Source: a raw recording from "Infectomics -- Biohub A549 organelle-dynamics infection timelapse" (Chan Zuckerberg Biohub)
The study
Live A549 human lung adenocarcinoma cells carrying fluorescent reporters are filmed on Mantis, a correlative label-free and light-sheet microscope, to collect organelle dynamics with and without flavivirus infection. With this marker, 9 uninfected fields (well A2) and 45 Zika fields (MOI 5, five other wells) were filmed.

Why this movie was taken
It is one uninfected control field, with no virus or vehicle added; nobody chose it for what it shows. Left: fluorescence, green = SEC61B (endoplasmic reticulum), magenta = pAL17 (viral infection reporter). From general knowledge, not the record, such sensors are ER-anchored and move into the nucleus once cut by viral protease. Right: label-free phase, same field, one plane. 57 frames, 30 min apart, 5 to 33 h after the other wells were infected (if the archive's 'hours post perturbation' marks the first frame); 0.260 µm per pixel. The record lists '9' for empty frames shown black, apparently frame 9, and no phase for frame 2. Fluorescence is a projection that may miss part of the cell depth, at gamma 0.7 with fixed contrast; bright parts can saturate. Bleaching, drift and focus are uncorrected. Fields of this well may overlap.

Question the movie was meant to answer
Without virus, how do the cells, their ER marker and the reporter's level and location behave over this period?

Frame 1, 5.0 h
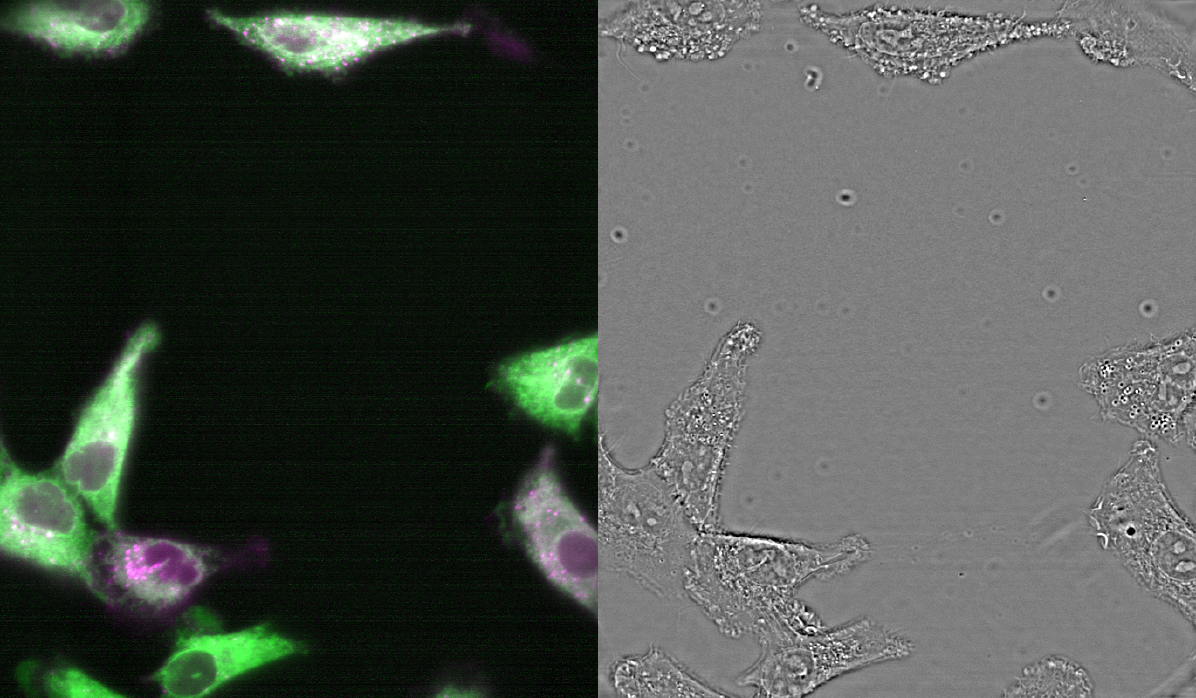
These A549 cells spread on an open substrate in small groups, so they have room to migrate and divide. SEC61B, a tail-anchored subunit of the translocon that feeds new proteins into the ER, marks that membrane system. It fills the cytoplasm densely around the nucleus, outlines the nuclear envelope and reaches into tapered processes, such as the long one extended by the upright cell of the lower cluster. In flavivirus infection, known from other work, the virus remodels the ER into replication compartments and its protease cuts viral polyprotein; sensors of this kind then release a fluorescent part that enters the nucleus (PMC9640912). This uninfected field tests how much ER change and reporter relocation occur anyway.

The cells now look viable: they are attached and spread, with intact nuclei, visible nucleoli and many granules or vesicles in phase, and none is rounded for mitosis. Expression differs greatly between cells, and SEC61B and pAL17 vary separately: the upright cell is strong in both, the SEC61B-rich cell at the bottom has little pAL17, and the SEC61B-poor cell and the one at the opposite edge have much. pAL17 is present over every nucleus, usually at about 0.7 to 0.9 of the level around it. It looks most nuclear in the SEC61B-poor cell only because little ER marker covers it; the upright cell's nucleus holds as much. Without virus this is a baseline, probably from incomplete ER anchoring, leaky cleavage or out-of-focus cytoplasm. The puncta may be Golgi or lysosomal, but no marker identifies them.

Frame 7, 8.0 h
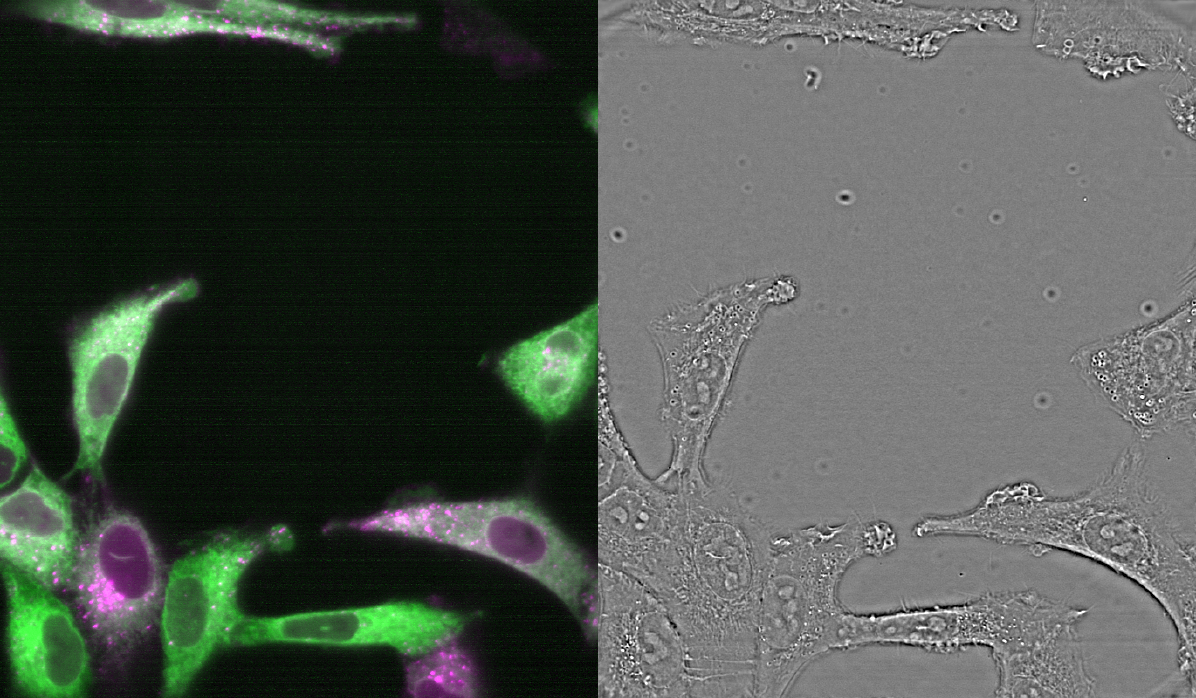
The cells are crawling and remodelling their shape without losing ER organisation, which is ordinary mesenchymal-type motility on open substrate. The upright cell moves its nucleus about 22 µm away from the lower cluster in 3 h while a thin tail still holds on; its front splits into two protrusions around 6.5 to 7.5 h, then resolves to one bent process. This probably reflects actin-driven protrusions competing before one wins, and phase shows ruffled tips on several cells. The cell near the opposite edge extends a long process toward the cluster, and other cells enter from below. SEC61B follows the changing bodies and still outlines the nuclei.

The upright cell and the SEC61B-poor cell change from indented to smoother oval nuclei as they reshape. In the latter, a persistent line crosses the nucleus and is probably a fold of the nuclear envelope. Nuclear pAL17 persists there, in the edge cell and, just as strongly, in the upright cell, supporting a stable virus-independent baseline across the culture. The puncta gather beside the SEC61B-poor cell's nucleus. No division is visible.

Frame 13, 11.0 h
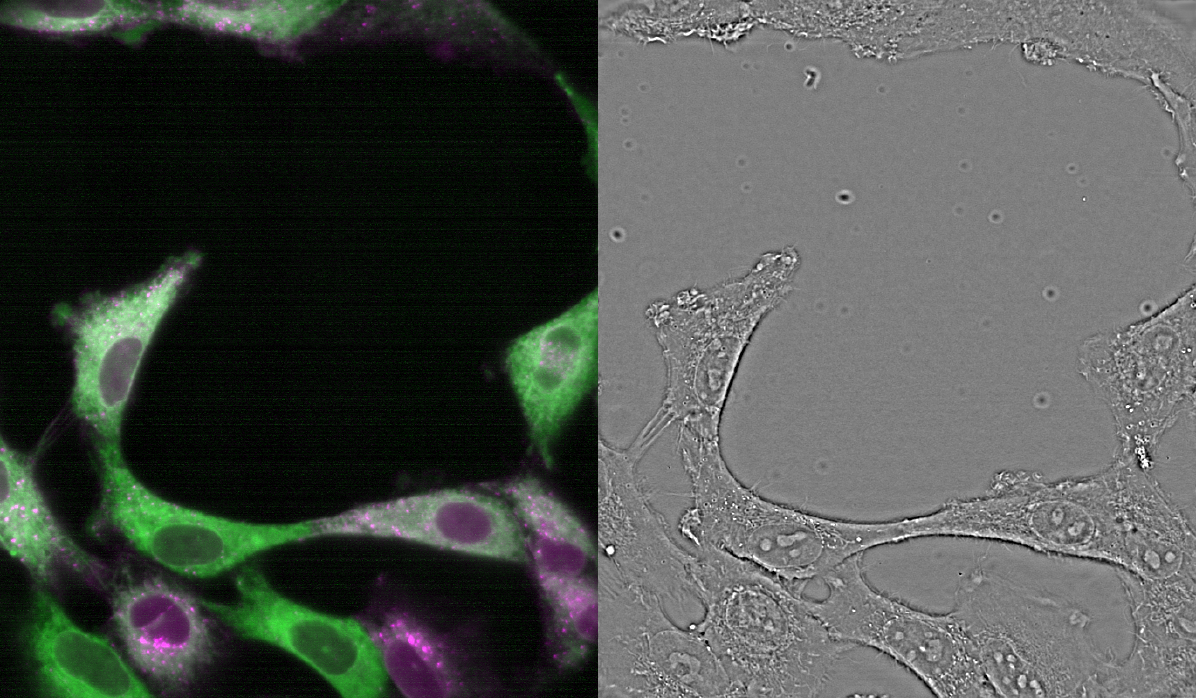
The cells are linking into a chain around the open substrate. The strongly SEC61B-positive cell beside the SEC61B-poor cell and the edge cell reach toward each other, and their tips meet around 8.5 h. The former then turns and stretches along that contact; by 10.5 to 11 h its other end meets the upright cell's tail. Another cell's process reaches the edge cell's group by about 10 h, and cells along the far border also join.

The smooth, concave free edges suggest tension, probably from actomyosin pulling between adhesions. Cadherins may hold the contacts, but neither is labelled. SEC61B levels still change sharply across the joins, so the cells touch without evident ER mixing.

The upright cell's body advances only about 3 µm, as if held by its neighbours. The SEC61B-poor cell becomes more compact but keeps its nuclear fold. Its nuclear pAL17 is 0.77 of the level around it at 11 h, against 0.80 in the edge cell, 0.83 in the upright cell and 0.70 in a SEC61B-rich cell with little reporter. The virus-free nuclear share is therefore alike in cells that look very different; what varies is how much pAL17 each cell makes.

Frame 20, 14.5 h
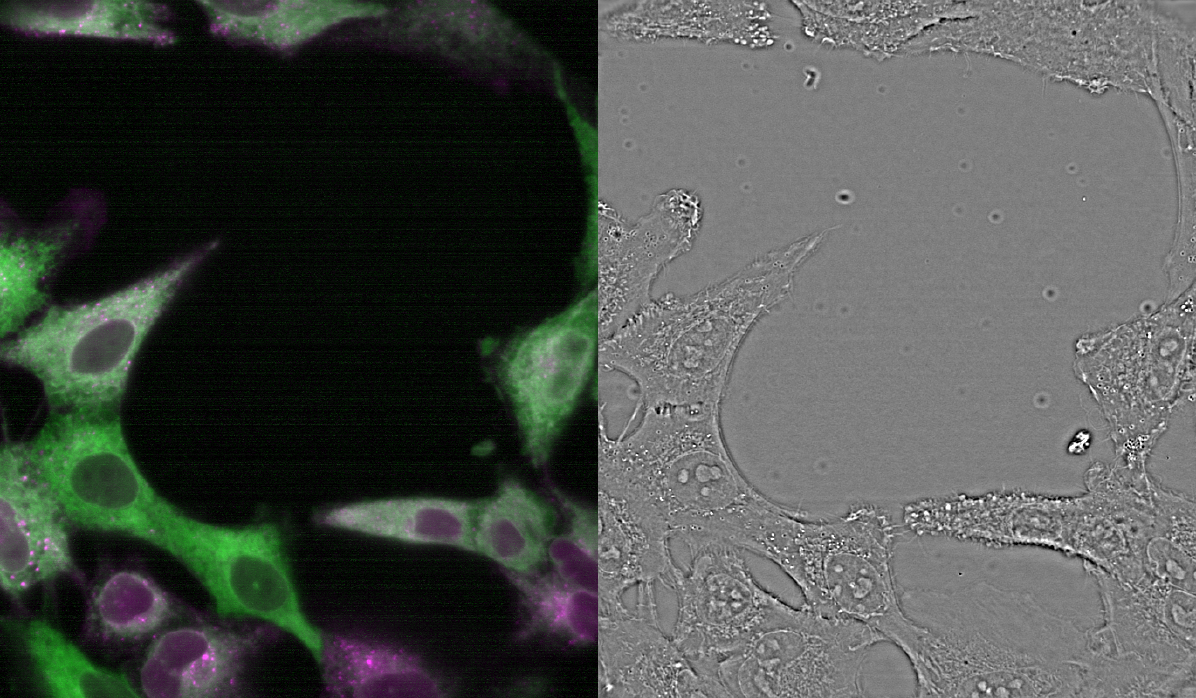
The culture is proliferating, and two cells divide. The SEC61B-poor cell has rounded by 11.5 h, with a pAL17-poor, ER-free centre where condensed chromosomes probably lie, and is two cells by 12 h. Its earlier compaction may have been mitotic preparation. One daughter then holds two unequal nuclear bodies, probably because its chromosomes were enclosed separately. The edge cell has an ER-free centre at 12.5 h and is in cytokinesis at 13 h, its halves joined by a narrow waist. Both pairs flatten again, with SEC61B in both daughters.

By 13 to 14.5 h all four daughter nuclei carry pAL17. In both divisions it left the chromosome region and later re-entered the reformed nuclei, as expected of a soluble pool re-imported after envelope breakdown. In the edge cell's daughter the nuclear share is about 0.8 of the cytoplasm at 13.5 h, as it was in the mother, so division restores the baseline rather than raising it.

The edge cell's link to the strongly SEC61B-positive cell thins before rounding is visible and is gone by 13 h; migration tension and mitotic retraction may both contribute. The SEC61B-positive cell shifts toward the upright cell, broadening that contact, and a lower neighbour joins behind it, re-forming the chain.

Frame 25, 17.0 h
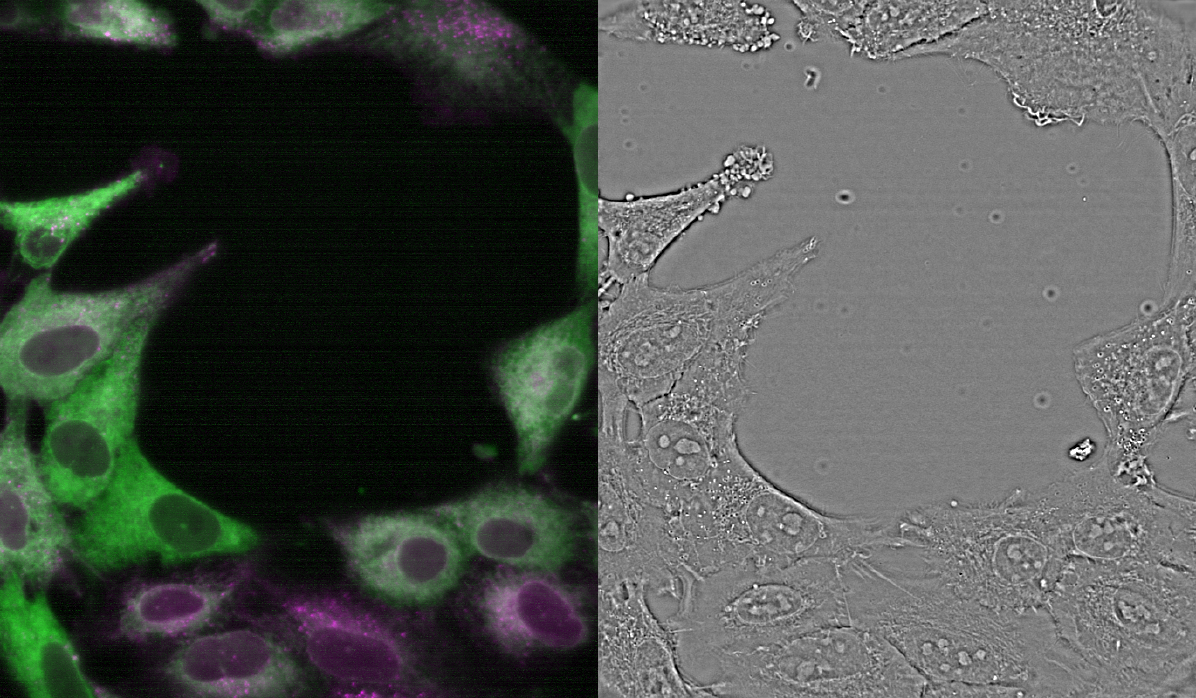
The cells keep dividing and are now closing their ring at the base of the open area. The edge-cell daughter that pointed toward the chain broadens by 15.5 h, and its front meets the chain by about 16 h. Both daughters flatten, probably as actin protrusions and new adhesions replace the mitotic shape.

Two cells on the far border round on retraction fibres at 15.5 h and are flat by 16 h. The SEC61B-rich cell beside the upright cell rounds at 16.5 h and reappears at 17 h with a small nucleus and a blebbing process. Division is likely, with a sister perhaps outside the field. Its pAL17 is low in the whole cell, so its pale nucleus reflects low expression, not a different route through mitosis.

The reporter is also dimming. Since 11 h nuclear pAL17 has fallen by about a third in the upright cell, which has not divided, and by nearly half from the edge cell to its daughters, with the cytoplasm falling too. Division therefore cannot be the only cause; bleaching or slower synthesis is probable, and neither suggests relocation.

The strongly SEC61B-positive cell slides along the upright cell's flank and its lower neighbour follows, suggesting contact-guided crawling. The upright cell's nucleus turns and shifts away from its pinned tip. ER networks stay intact.

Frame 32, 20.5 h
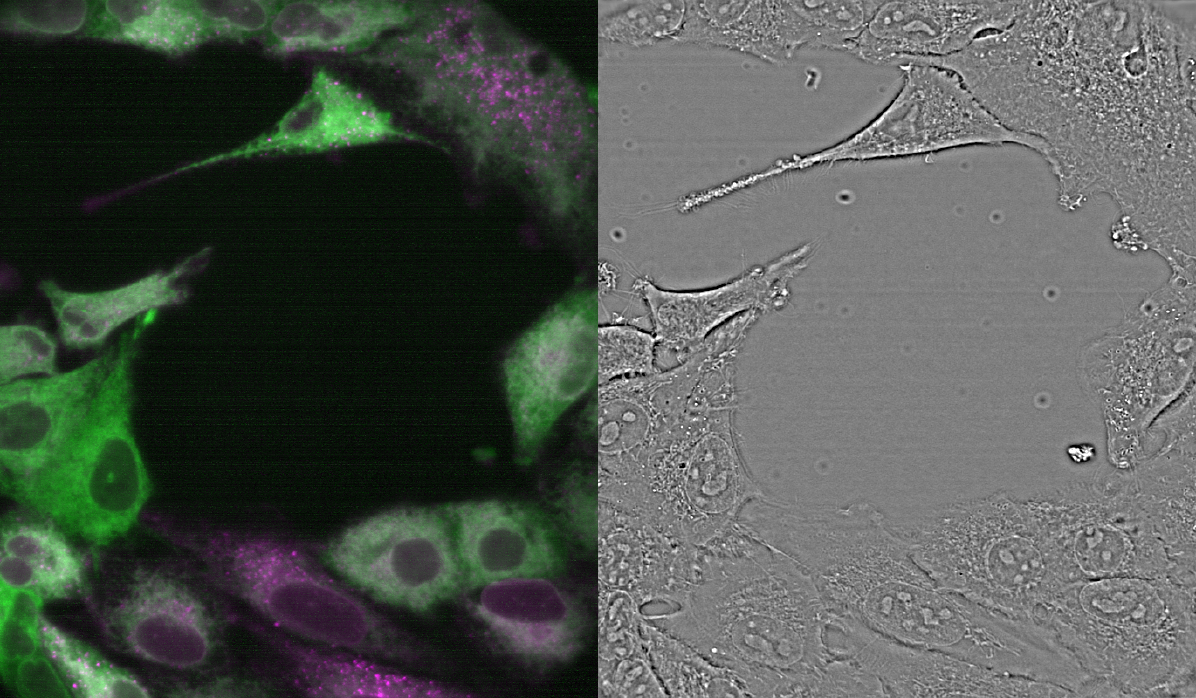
The system is loosening contacts through migration and division. The SEC61B-rich cell beside the upright cell crawls out as a compact, blebbing spindle, held by thin tethers that stretch until 19.5 h and are gone by 20 h. Within the next half hour it advances about 25 µm, spreads into a triangle and reaches the far border, trailing a long tail. Probably its rear adhesions gave way and new front adhesions took hold. Its pAL17 is low throughout the cell.

The upright cell divides. Its nucleus shows bright folds at 19.5 h, probably envelope wrinkling at mitotic entry. By 20 h it has contracted around an irregular ER-free centre, which pAL17 also leaves, and by 20.5 h it is two small cells. One keeps a process near the mother's old tip, so rounding was incomplete. SEC61B is inherited by both.

A SEC61B-rich cell at the lower corner contracts around an ER-free centre at 18 h, and small nuclei there later suggest division. A puncta-bearing cell beside the lower cluster rounds on retraction fibres at 19.5 h, is compact at 20 h and has a two-lobed nucleus at 20.5 h, so it probably divides too, with a sister out of view. The cells below keep the same moderate nuclear share of pAL17.

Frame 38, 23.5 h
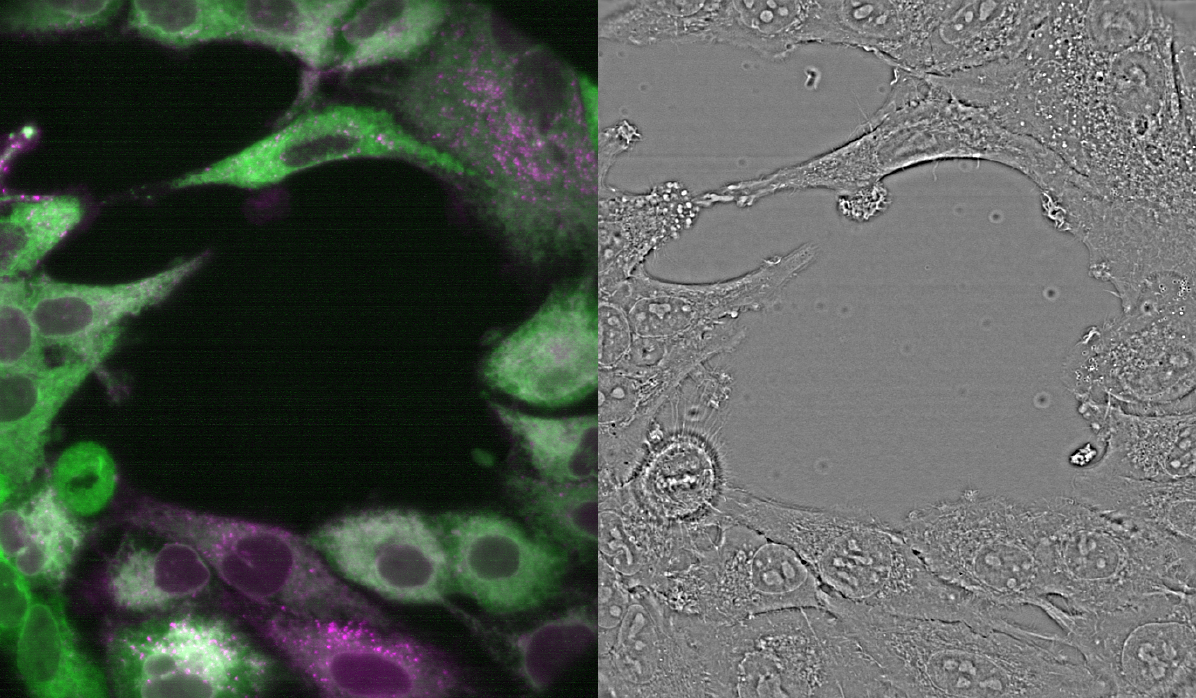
The open area is being reshaped by another division and by new contacts. The SEC61B-rich cell bordering the lower part of the gap, still flat at 23 h, has rounded by 23.5 h on radiating retraction fibres. Its ER surrounds a bar-shaped ER-free zone that matches a band in phase, probably a metaphase plate with chromosomes excluding the ER. On the opposite border a small blebbing cell pushes in at 22.5 h and shows a lobed nucleus by 23.5 h, probably newly divided out of view.

The upright cell's two daughters flatten with intact ER. The one with the process goes from a lobed to a smooth oval nucleus by 21 h, probably as its envelope expands after mitosis. pAL17 re-enters both: at 21 h their nuclei are slightly brighter than the thin cytoplasm around them, and the first daughter is back near 0.75 by 23 h. Import of a soluble pool into small nuclei and the compact cell shape may both contribute.

The migrant cell stops advancing and spreads along the far border as a concave arch, while its tail withdraws over hours. At 23.5 h a puncta-rich newcomer meets the remnant. SEC61B leaves the tail's outer end, but faint pAL17 remains there and in a ruffle under the cell, consistent with some reporter being off the ER.

The lower cells crowd and shift; no new widespread relocation appears.

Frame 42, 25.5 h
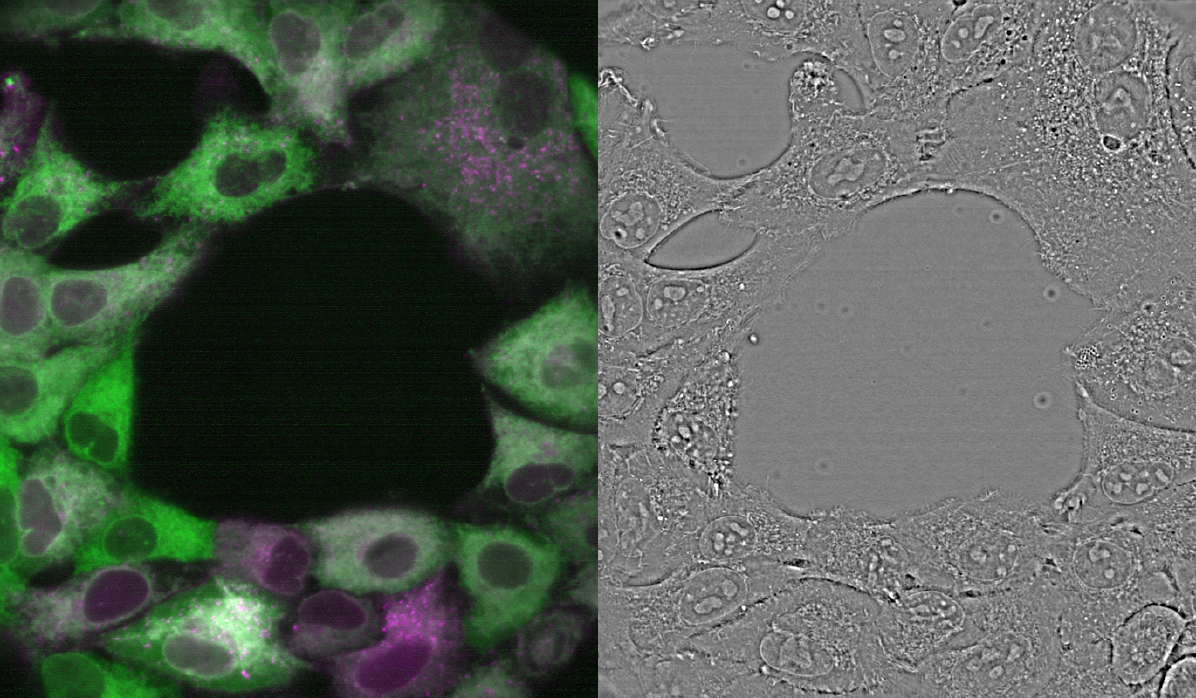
The system is adding cells along the gap while closing it, the main gap shrinking by nearly a fifth in these 2 h. The metaphase SEC61B-rich cell has become two daughters by 24 h; they re-spread along the gap's margin with dense ER and clear nuclear outlines. The lower nucleus becomes rounder, whereas the upper stays deeply cleft, probably because chromosome groups were enclosed as lobes. pAL17 is very low in both daughters, in nucleus and cytoplasm alike.

The neighbouring SEC61B-poor cell has folds in its nucleus at 24 h and contracts into a spindle with a reporter-poor central zone by 24.5 h. At 25 h it is two cells with pAL17 already back in small nuclei and puncta beside them; both nuclei enlarge by 25.5 h. The two divisions look different because the cells express different amounts of reporter; in one daughter of each, the nucleus holds a similar 0.6 to 0.7 of the surrounding level. A third cell, near the lower corner on the opposite side, enters mitosis at 25 h with an irregular clear centre and is rounded at 25.5 h.

The migrant cell draws in its long arms and broadens between neighbours. An upper-daughter process now reaches it, enclosing a lens-shaped gap. Smooth concave margins are consistent with actomyosin tension.

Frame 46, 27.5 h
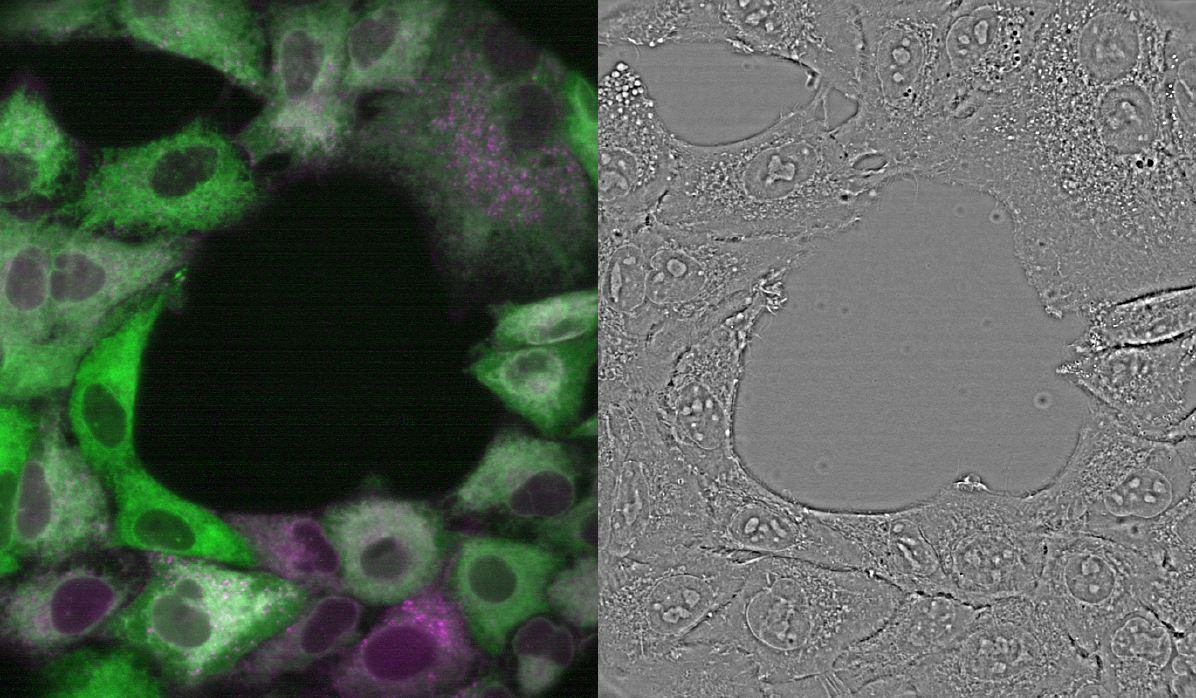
The cells around the gap are dividing and spreading at once, and advancing fronts now narrow its upper part; the main gap loses about 7% of its area. The SEC61B-positive cell opposite the SEC61B-rich daughters is flat at 26 h, a tight sphere at 26.5 h and two angular cells by 27 h. Both still have compact, phase-dark edges at 27.5 h, when one measurable nucleus has pAL17 at about 0.6 of its surroundings, the usual baseline. The cell that entered mitosis near the lower corner is two cells with lobed nuclei by 26.5 h.

The broad, puncta-rich cell with two nuclei pushes its lamella inward behind brief ruffles, probably driven by actin polymerisation. The migrant cell and the upright cell's daughters spread together until the lens-shaped gap between them closes, but a small opening appears on the migrant's far side, so contacts are being traded.

The upper SEC61B-rich daughter extends a thin, SEC61B-beaded process along its neighbour, and the pair stretches into a taut concave margin. Its cleft nucleus becomes a smooth oval, as does the lobed nucleus of the newborn-like cell on the opposite border, so these clefts were temporary. The migrant's nucleus keeps an indentation, however, and one of the upright cell's daughters gains a notch hours after division, so clefting is not only a mitotic remnant. No widespread gain in nuclear pAL17 appears.

